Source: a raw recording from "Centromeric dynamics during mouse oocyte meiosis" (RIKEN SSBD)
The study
A collection of confocal time-lapses of mouse oocytes in meiosis, made to follow SUMO, PIAS ligases, Sgo2 and PP2A at centromeres, and centromeric cohesion.

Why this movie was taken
It is one of a set comparing tagged SUMO2 and SUMO3 in conjugatable (gg) and non-conjugatable (ga) forms, and probably UBC9, the SUMO-conjugating enzyme. By its folder name, this oocyte expresses SUMO2 gg, the form that can be attached to other proteins. Green is the tagged SUMO; magenta is not named and is probably H2B-mCherry (chromosomes). It is one of two recordings in the session, probably consecutive parts; the stage at the first frame is not recorded. No drug or other treatment is stated. One view, 112 frames about 6.62 min apart, 0 to 734.3 min; 0.085 µm per pixel, field 30 µm, so only part of the oocyte is seen. Each frame is a maximum projection of 10 planes 2.7 µm apart, so depth is lost and overlapping objects may merge. Smoothed, gamma 0.8, one fixed contrast per channel; bleaching uncorrected. One frame is missing (black). Whole-field jumps are probably microscope re-centring. Not chosen for its content, it may be uneventful.

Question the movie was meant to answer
Where is conjugatable SUMO2 relative to the chromosomes, and do its distribution and the chromosome arrangement change over time?

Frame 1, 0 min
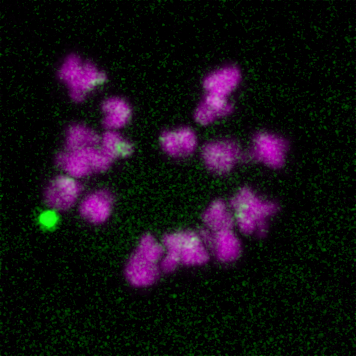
A mouse oocyte enters meiosis I with 20 bivalents, each a pair of homologous chromosomes joined by crossovers and by cohesin along the arms. After the nuclear envelope breaks down, a spindle without centrosomes gathers and bi-orients them. Separase then cuts arm cohesin, while Sgo2-PP2A protects the cohesin at centromeres so that sister chromatids stay together until meiosis II. SUMO2 gg can be conjugated by UBC9, often helped by PIAS ligases, so local enrichment probably marks sumoylated proteins, although free or non-covalently bound SUMO would look the same. The movie asks where this pool sits as the chromosomes move.

The oocyte is probably in early prometaphase I. Its chromosomes, presumably marked by H2B, are condensed into separate compact bodies spread in an open ring around a chromosome-poor centre, with no metaphase plate. SUMO2 shows no nucleus-shaped pool, which fits an open nucleus. Fewer than 20 bodies can be told apart, as expected if bivalents overlap in projection.

SUMO2 is faint on the chromatin and concentrates in small patches, several on the side facing the ring's centre. These may be pericentromeres, but no centromere marker confirms it. The brightest SUMO2 focus lies beside a chromosome, off the chromatin: perhaps a nuclear-body remnant or an aggregate of the expressed protein.

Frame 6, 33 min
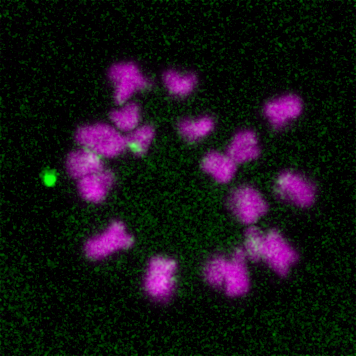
The bivalents are still being sorted on what is probably an early spindle: they stay around the open centre, with no plate. Clumps loosen into more separate bodies and the ring becomes rounder, through small shifts over successive frames. In mouse oocytes, other work describes bivalents gathering into a belt around the microtubule mass before stable bi-orientation. This ring could be such a belt seen roughly end-on, but neither the spindle nor kinetochore attachment is labelled.

SUMO2 remains patchy on chromatin. One inward-facing patch persists on a bivalent, whereas the stripes on the bivalents across the ring become weaker after about 7 min, through local desumoylation, rotation or bleaching. A faint SUMO2 haze fills the ring's centre slightly above the surroundings, possibly a spindle-associated pool.

The off-chromatin focus shrinks and, by 33 min, lies clear of its neighbouring chromosomes, so it is probably not a stable chromosomal structure. It may be dissolving or drifting out of the imaged depth; bleaching alone explains this poorly, because the bivalent patch persists.

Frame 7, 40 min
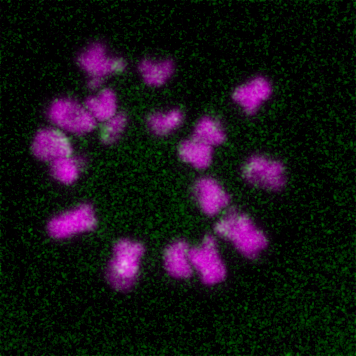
The bivalents keep their open-ring arrangement and still form no plate. Apart from a shared displacement, probably re-centring or drift of the whole oocyte, they make only small adjustments: two neighbours that overlapped now look more distinct, and a few others tilt. Bivalent sorting is therefore still slow, with no sign of a coordinated move to an equator.

The clearer change is in SUMO2. The off-chromatin focus is gone from where the shared shift should have carried it, and the strong inward-facing patch on the bivalent becomes weak and diffuse. Both fade within one interval, so that patch no longer argues against a common cause, as I suggested at 33 min. Local desumoylation or dispersal is possible, but so is a change in focal depth; the focus may also have left the nearby field edge. Faint SUMO2 patches remain on other bivalents, and small spots stand out on one at the opposite side of the ring, so chromosomal enrichment is not lost overall. The weak central haze also persists.

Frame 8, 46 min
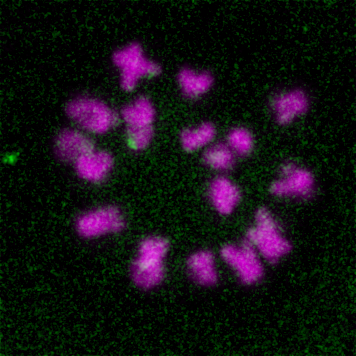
The bivalents are still being sorted individually in prometaphase I, with no move toward a plate. After subtracting the large shared shift, one bivalent on the ring's inner side has moved about 1 µm toward the open centre, pulling away from the neighbour it nearly touched. Nearby, two bivalents that were side by side have separated by a similar distance, one now touching its other neighbour. Moves this small and uncoordinated fit changing, still unstable microtubule attachments, although tilting in depth could contribute.

SUMO2 is again concentrated at the inward-facing tip of one bivalent, and the off-chromatin focus is back, well outside the ring. The 40 min fading was therefore not lasting dispersal: the focus had probably just left the field, while the patch may have fallen between the widely spaced planes. Rapid re-sumoylation is possible but not needed. That a sharp patch returns at the same tip favours a stable, localized SUMO2 pool, perhaps pericentromeric; other bivalents keep only faint patches.

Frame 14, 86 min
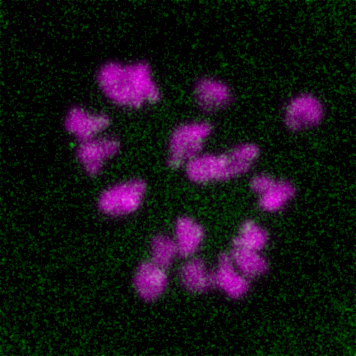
The bivalents are still in prometaphase I but now move further, so the ring becomes less regular without forming a plate. The bivalent with the inward SUMO2 patch moves about 3 µm toward the former open centre, mostly after 60 min. Another inner bivalent crosses toward the cluster at the far side of the ring, largely by 73 min, while several neighbours bunch together, including two outer bivalents that merge in projection. Such independent, gradual moves fit microtubule-driven sorting with attachments still changing, although neither microtubules nor kinetochores are labelled.

The SUMO2 patch weakens progressively from 53 min to a faint trace, so I was too quick to call it stable at 46 min. Desumoylation is possible, but so are rotation and depth changes as its bivalent moves. Bleaching alone fits less well, because small SUMO2 spots on another bivalent are clear between 66 and 79 min before dimming. The off-chromatin focus shrinks by 73 min; a tiny spot beside the outer bivalents at 86 min may be its remnant. The faint central haze persists between the chromosomes.

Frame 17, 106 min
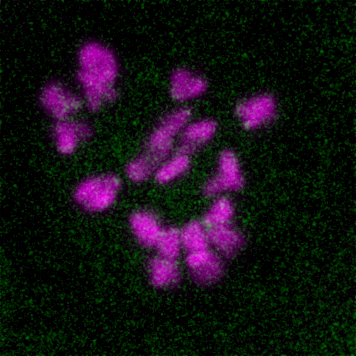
Some central bivalents probably begin to come under opposing pulls from microtubules, although the set as a whole is still in prometaphase I without a plate. The two neighbouring central bodies become narrower and nearly parallel. One lengthens from about 4 to 7 µm, mostly after 93 min; the other resolves by 99 min into two dense lobes joined by fainter chromatin. Homologues pulled apart but still held by crossovers and arm cohesin could look like this. So could bivalents tilting into the plane or lying end to end: an extra lobe appears at 93 min, so the long body may include two. A neighbour also reorients into a V by 99 min, and the bivalents at the far side bunch more closely.

SUMO2 stays in weak patches, now at inward-facing tips of outer bivalents and between two bunched ones, fitting pericentromeres without proving them. The haze among the chromosomes persists. The tiny spot from 86 min is gone by 93 min, so linking it to the earlier focus was speculative.

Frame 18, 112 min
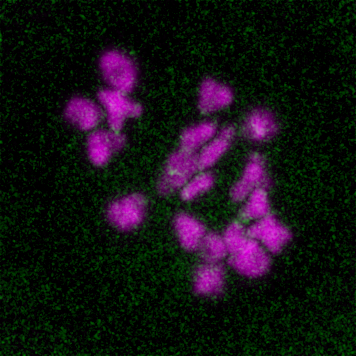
The bivalents are still reorienting one by one in prometaphase I, and the central set now looks less like stretched bivalents. The two dense lobes lose most of the faint chromatin between them: one becomes a slim rod, with a narrow gap separating it from the other. The longer body also divides into a dense and a fainter part. My 106 min reading of homologues under opposing pulls is therefore weakened; separate bivalents aligned end to end are likelier, although a link in depth cannot be excluded.

Beyond a shared shift and a slight turning of the ring, one outer bivalent moves about 2 µm inward and becomes rounder, probably tilting end-on. The merged outer pair separates, while the far cluster stays bunched.

SUMO2 follows these reorientations: it now lies over the middle of the rounded bivalent rather than at its edge. A small focus appears on the fainter central body, and the patch between bunched bivalents persists. This fits localized chromosomal pools, perhaps pericentromeric, coming in and out of view more than new sumoylation.

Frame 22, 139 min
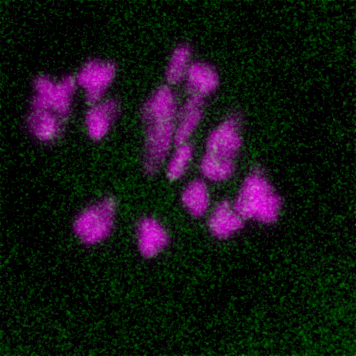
The bivalents are still in prometaphase I without a plate, but the central ones now reorient together. The long central bodies turn by roughly 20-25°, mostly after 126 min, while the chromosomes as a set turn only slightly, by about 10°. Outer bivalents beside and across from them largely keep their places, and one at the ring's lower side moves about 3 µm the opposite way, toward its neighbour. This fits local alignment on microtubules better than rotation of the whole spindle or oocyte, although tilting in depth could contribute.

Three central bodies become elongated and nearly parallel by 126 min, perhaps aligned by microtubules along a forming spindle axis. The middle one then resolves into a faint slim rod and a short, denser one, which favours bivalents lying end to end, as I suggested at 112 min. Its neighbour remains about 7-8 µm long, so stretching of a bivalent is still possible there, while the third becomes a compact two-lobed body. The lower outer bivalents also spread apart.

SUMO2 loses the 112 min patch between bunched bivalents by 119 min. By 139 min it marks the end of the short rod and the junction between the two lobes. These weak patches still fit localized, perhaps pericentromeric, pools whose visibility changes with orientation.

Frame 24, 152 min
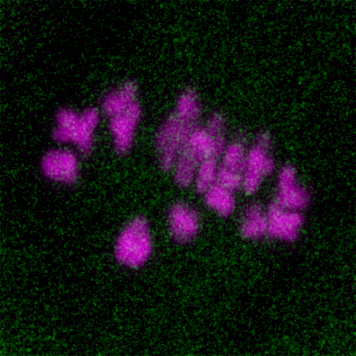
Some bivalents are now probably beginning to align with one another, although the oocyte is still in prometaphase I. By 152 min about six or seven slim central bodies lie roughly parallel and side by side in a slanted row, as bivalents pulled toward opposite poles can. This could be the start of a plate, but the left-hand cluster and two outer bivalents remain outside it, the spindle is unlabelled, and projection may exaggerate the packing. After the shared shift and slight turning, one of these two outer bivalents moves about 2 µm toward the row, mostly after 146 min.

The 7-8 µm central body resolves into two offset bodies by 146 min, so it was probably two bivalents end to end, not one stretched as I left open at 139 min. The two-lobed body likewise separates into two parallel rods by 152 min.

SUMO2 appears briefly at the junction of the offset bodies at 146 min, then only weak traces and the faint haze remain. Shifting orientation or depth explains this as well as desumoylation.

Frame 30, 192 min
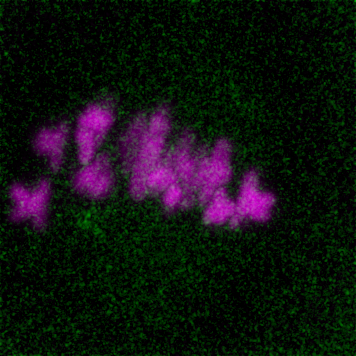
The oocyte is probably gathering its bivalents toward an equator, which strengthens the 152 min hint of a forming plate. The smaller outer bivalent is no longer separate at 159 min and has probably joined the row. The larger one closes on the upper-left bivalent, its separation falling from about 10 to 4 µm, mostly after 179 min. By 192 min most chromatin lies in a shorter, slanted band of nearly parallel bodies. This fits late prometaphase congression, by kinetochore pulling or motors pushing along microtubules, although rotation in depth could exaggerate it.

Alignment is still unstable: two bodies at the row's lower edge stand clear at 179 min, then overlap it again by 185 min. The left-hand pair also remains outside the band.

SUMO2 shows no lasting chromosomal focus. A weak, diffuse off-chromatin patch appears beside the larger outer bivalent at 179 min and below it at 192 min; another appears intermittently at the field's edge across the band. These could be spindle-pole pools or small aggregates, and no marker distinguishes them.

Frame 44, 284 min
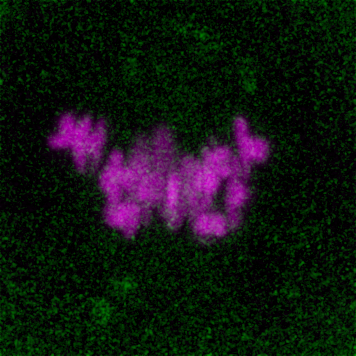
The oocyte is moving from late prometaphase toward metaphase I. Two of the left-hand bivalents join the band by 225 min. The cross-shaped one and its neighbour stay outside until they bunch at its upper-left end by 271 min. Most bivalents now lie in one crowded band, slim ones roughly parallel and crossing its width, as expected if homologues face opposite poles. Alignment is not locked: a compact body protrudes below the band at 238 and 271 min, then is back at its edge by 284 min, and the left-end cluster still stands slightly apart.

Diffuse SUMO2 patches now lie off the chromatin on both sides of the band and turn with it as it levels by about 15° after 251 min. This favours spindle-pole pools over the random aggregates I left open at 192 min. On the lower side a second clump appears by 218 min, about 13 µm from the chromosome centre, while the earlier one still lies 6-8 µm away. The nearer clump then moves outward to about 10 µm by 278 min, so the two draw together. Across the band several clumps form a broad arc 10-14 µm away. Gathering of scattered microtubule-organizing centres into poles could look like this, but no pole marker is present. SUMO2 on chromatin remains weak, without a lasting focus.

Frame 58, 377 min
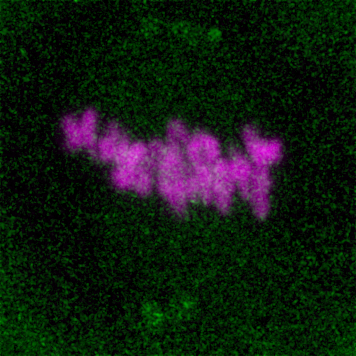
The oocyte now holds what is probably a metaphase I plate, as the last stray bivalents settle between opposing pulls. One compact bivalent moves off the band toward the lower SUMO2 patch, standing clear at 291 min and again at 318 min, with contact in between. It is back against the band by 324 min and can no longer be picked out at 344 min, a late error-correction-like excursion. The band then narrows from about 9 to 6-7 µm across while keeping most of its length, so alignment has tightened along the probable pole-to-pole direction. The left-end cluster joins the band as a chain, although its tip remains slightly offset. No homologues separate, so arm cohesin presumably still holds the bivalents together.

SUMO2 persists off the chromatin on both sides. The lower patch varies between one and two clumps, while the upper becomes a shallow arc of spots. Their separation stays near 22-23 µm late in the interval, strengthening the spindle-pole interpretation and suggesting a stable spindle length. Chromosomes show only weak SUMO2 specks.

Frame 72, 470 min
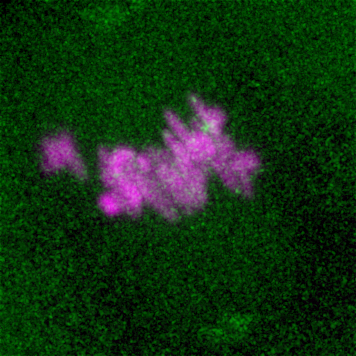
The oocyte is still in metaphase I, but its plate loosens after about 423 min instead of tightening further. Bivalents first stay in one band and the left-end chain draws in. Slim bodies then protrude toward both poles by 456 min, and the left-end bivalent stands apart from the band, displaced toward the upper pole. This fits unequal or renewed pulling on kinetochores, or an approach to anaphase I, but no two separating sets appear, and tilt in depth may add to the raggedness.

The SUMO2 pole pools and plate turn together by roughly 20°, so the spindle probably rotates. The upper pool is compact at 410-423 min, then diffuse. Pool separation rises from about 23 to 28 µm, so my "stable spindle length" at 377 min no longer holds; elongation is likely, though the pools' edges are vague.

A SUMO2 focus on upper-right bivalents appears at 456 min and sharpens by 470 min, perhaps pericentromeric. The cytoplasmic SUMO2 haze more than doubles through the whole interval, smoothly, and SUMO2 on the chromosomes rises more modestly. Continued expression of the tagged protein explains such a steady rise better than a change of imaging depth.

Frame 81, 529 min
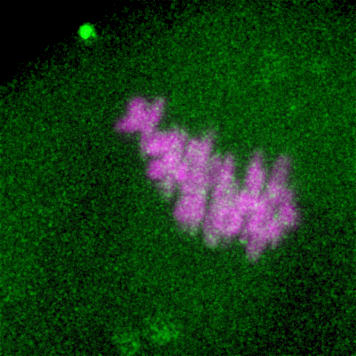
The oocyte is still in metaphase I, and it restores its plate instead of entering anaphase, so the anaphase approach I considered at 470 min loses support. The stray left-end bivalent rejoins the band by 490 min, and the upper-right protrusion is drawn in. By 516 min many bivalents are slim, evenly spaced rods pointing toward the two SUMO2 pools, as expected if homologous kinetochores pull poleward against intact arm cohesin. The left-end bivalent stays attached but slightly offset.

The band tilts by about 40° and the line between the pools turns in the same direction by about 50°, while the nearest oocyte edge hardly changes its bearing, so the spindle itself rotates. Pool separation is about 26 µm, so elongation has not clearly continued. The oocyte's edge comes into view, and the nearest bivalent ends about 7 µm from it instead of about 10-11 µm. The chromosomes as a whole come only about 2 µm closer, so this is mostly turning with at most slight migration toward the cortex.

The 470 min SUMO2 focus fades by 490 min, leaving weak specks, some at rod tips. A bright SUMO2 spot at the oocyte margin at 529 min, absent at 516 min, may be an aggregate or extracellular debris.

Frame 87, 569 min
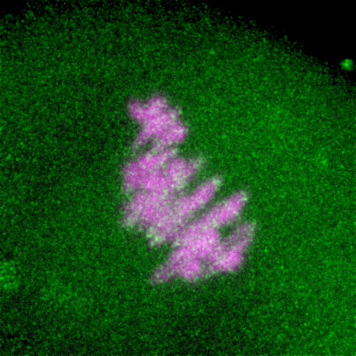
The oocyte remains in metaphase I, with its bivalents held under poleward tension and no separation of homologues. Instead, the rods and the line between the SUMO2 pole pools turn together by about 25-35°, gradually rather than in one jump, and the nearest oocyte edge changes orientation in the same sense. Rotation of the whole oocyte probably explains much of this. The bright marginal spot drifts away from the chromosomes before leaving the field, so it is probably extracellular; another spot later lies clearly outside the edge.

The upper SUMO2 pool stays roughly 5-8 µm from the edge and the chromosome centre about 16 µm from it, so the spindle makes no clear further approach to the cortex, although the pool is faint and depth is lost. The left-end bivalent stays loosely attached.

SUMO2 marks several pole-facing rod tips, clearest at 562 min. Mouse centromeres sit near chromosome ends, so this strengthens the pericentromeric interpretation.

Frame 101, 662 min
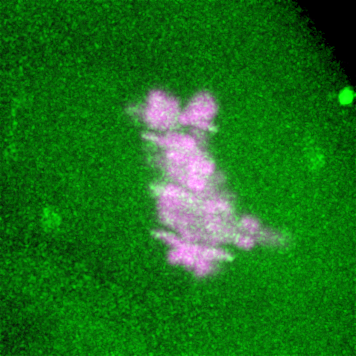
The oocyte is still in metaphase I, with its bivalents stretched more clearly between the poles but no homologues separating. From about 615 min many bivalents show a dense, rounded middle with thin tips drawn toward the poles. This fits kinetochores pulling centromeres poleward while crossovers and arm cohesin resist. Near one end of the plate, a slim bivalent arm points several micrometres toward the upper-right pole from 602 min and stays displaced at 662 min, suggesting unequal pull. At the other end, two round bodies stay about 3.5 µm apart from 602 min, so they are not starting anaphase.

SUMO2 now caps many tips on both sides of the plate, the strongest support yet for a pericentromeric pool. One pole pool is a single compact body from about 602 min; the one nearer the cortex is a broad arc of clumps that gathers by 662 min, as in pole focusing. The pools turn with the plate by about 20° after 628 min. Over the whole interval the nearest oocyte edge turns further than the spindle, which ends nearly perpendicular to it, one pole about 5-6 µm from the edge. The pools lie only 23-24 µm apart, so the elongation I called likely at 470 min was not lasting. The cytoplasmic SUMO2 haze keeps brightening steadily, as continued expression would give.

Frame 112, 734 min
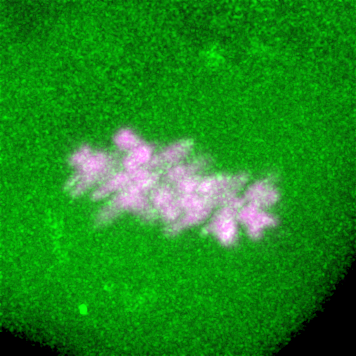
The oocyte ends the recording still in metaphase I, with homologues held together and no anaphase or polar body in view. Over 12 h in meiosis I is long for mouse oocytes. Poorly attached bivalents keeping the spindle checkpoint active could explain it, as could imaging stress or SUMO2 expression; nothing here separates these.

The plate and SUMO2 pole pools turn together by about 120°, faster after 688 min. The nearest oocyte edge swings the same way but only about half as far, so part of this is probably rotation of the oocyte and the rest rotation of the spindle within it. The spindle goes from nearly perpendicular to the edge to strongly oblique: the leading pool's distance from the edge grows from about 6 to 9-10 µm by 728 min, while the chromosome centre stays about 16 µm away. The pools stay 21-23 µm apart, so neither elongation nor further migration is evident.

The slim arm stays drawn poleward through 721 min, then shortens. The two round end bodies stay neighbours. By 734 min compact bodies protrude on both sides, so the plate loosens, through uneven pulling or tilt.

SUMO2 caps follow rod tips during the turn, supporting a pericentromeric pool, but look weaker at 734 min, when SUMO2 on the chromosomes as a whole has also dropped relative to the cytoplasm. The leading pole pool stays recognizable through 728 min and is no longer distinct at 734 min, possibly from depth.

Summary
In meiosis I, spindle microtubules pull homologous kinetochores toward opposite poles while crossovers and arm cohesin hold each bivalent together. Balanced pulling gathers the bivalents at the equator until separase cuts arm cohesin. Here the oocyte probably began in prometaphase I, with condensed bivalents in an open ring (0-40 min). They then shifted individually, became slim and roughly parallel by 152 min, and mostly joined one band by 284 min. A probable metaphase plate formed by 377 min. It loosened at 456-470 min, with one bivalent standing apart, recovered by 516 min, and was ragged again at 734 min. From about 615 min, thin bivalent tips pointed poleward from denser middles, as expected under tension. Plate and SUMO2 pole pools turned together, by about 120° after 662 min; the oocyte edge turned only about half as far, so the spindle probably also rotated within the cell. No anaphase or polar body appeared. Spindle, kinetochores and cohesin were unlabelled, so attachment, tension and cohesion are inferred.

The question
Partly answered. Chromosome rearrangement is clear: ring (0 min), parallel row (152 min), then plate (377 min onward). SUMO2 gg first forms weak patches on chromatin, many facing the ring's centre (0-112 min). Clumps then flank the band, convincingly from 225-284 min, and SUMO2 marks pole-facing bivalent tips at 562 min and more widely from 615 to 721 min. Some caps remain at 734 min. This fits pericentromeres, where SUMO2/3 is reported to concentrate (PMC4616058), and spindle poles, but neither was labelled. Amounts also change. SUMO2 on chromatin above the cytoplasm falls by about half over the first 200 min while H2B stays level and the cytoplasm does not dim, so simple bleaching explains it poorly. It then rises past its starting level by about 440 min, and the cytoplasmic signal climbs steadily from about 320 min, faster than the chromatin. That rise probably reflects continued expression; a SUMO3 ga oocyte of the set brightens similarly. Individual patches still vary with orientation and depth. The ga oocyte shows no obvious persistent pole pools or tip caps, which hints that they need conjugation. But it carries a different SUMO, was dimmer while in metaphase I and is one cell, so this is not shown.

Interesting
1. The bivalents reach a plate late and do not separate by 734 min. Two other oocytes of the set, also recorded from a ring of bivalents, separate homologues after about 344 min (SUMO3 ga) and 443 min (SUMO2 gg), so neither imaging nor SUMO2 gg expression prevents division in every oocyte, although expression levels may differ. One bivalent can keep the checkpoint active in mouse oocytes (PMC3220673), so poorly attached bivalents are a plausible cause. The absence of anaphase is clear; a true arrest is not. Compare more gg, ga and uninjected oocytes, track Mad2 and securin, and inhibit Mps1.

2. SUMO2 pools keep station on both sides of the plate, 21-28 µm apart, and turn with it; separate clumps draw together at 218-278 min and again by 662 min. They may be sumoylated proteins at acentriolar spindle poles that are being focused. I am fairly confident of a pole association, less of conjugation. Co-label pericentrin and tubulin, compare ga, and inhibit sumoylation.

3. Bivalents at the plate's ends align less stably: the left-end one strays at 470 min and rejoins by 490 min, and a slim arm stays drawn poleward at 602-721 min. Unequal or erroneous attachments could do this; I am moderately sure, since tilt contributes. Image kinetochores with finer depth sampling, test cold-stable microtubules, and inhibit Aurora B/C.

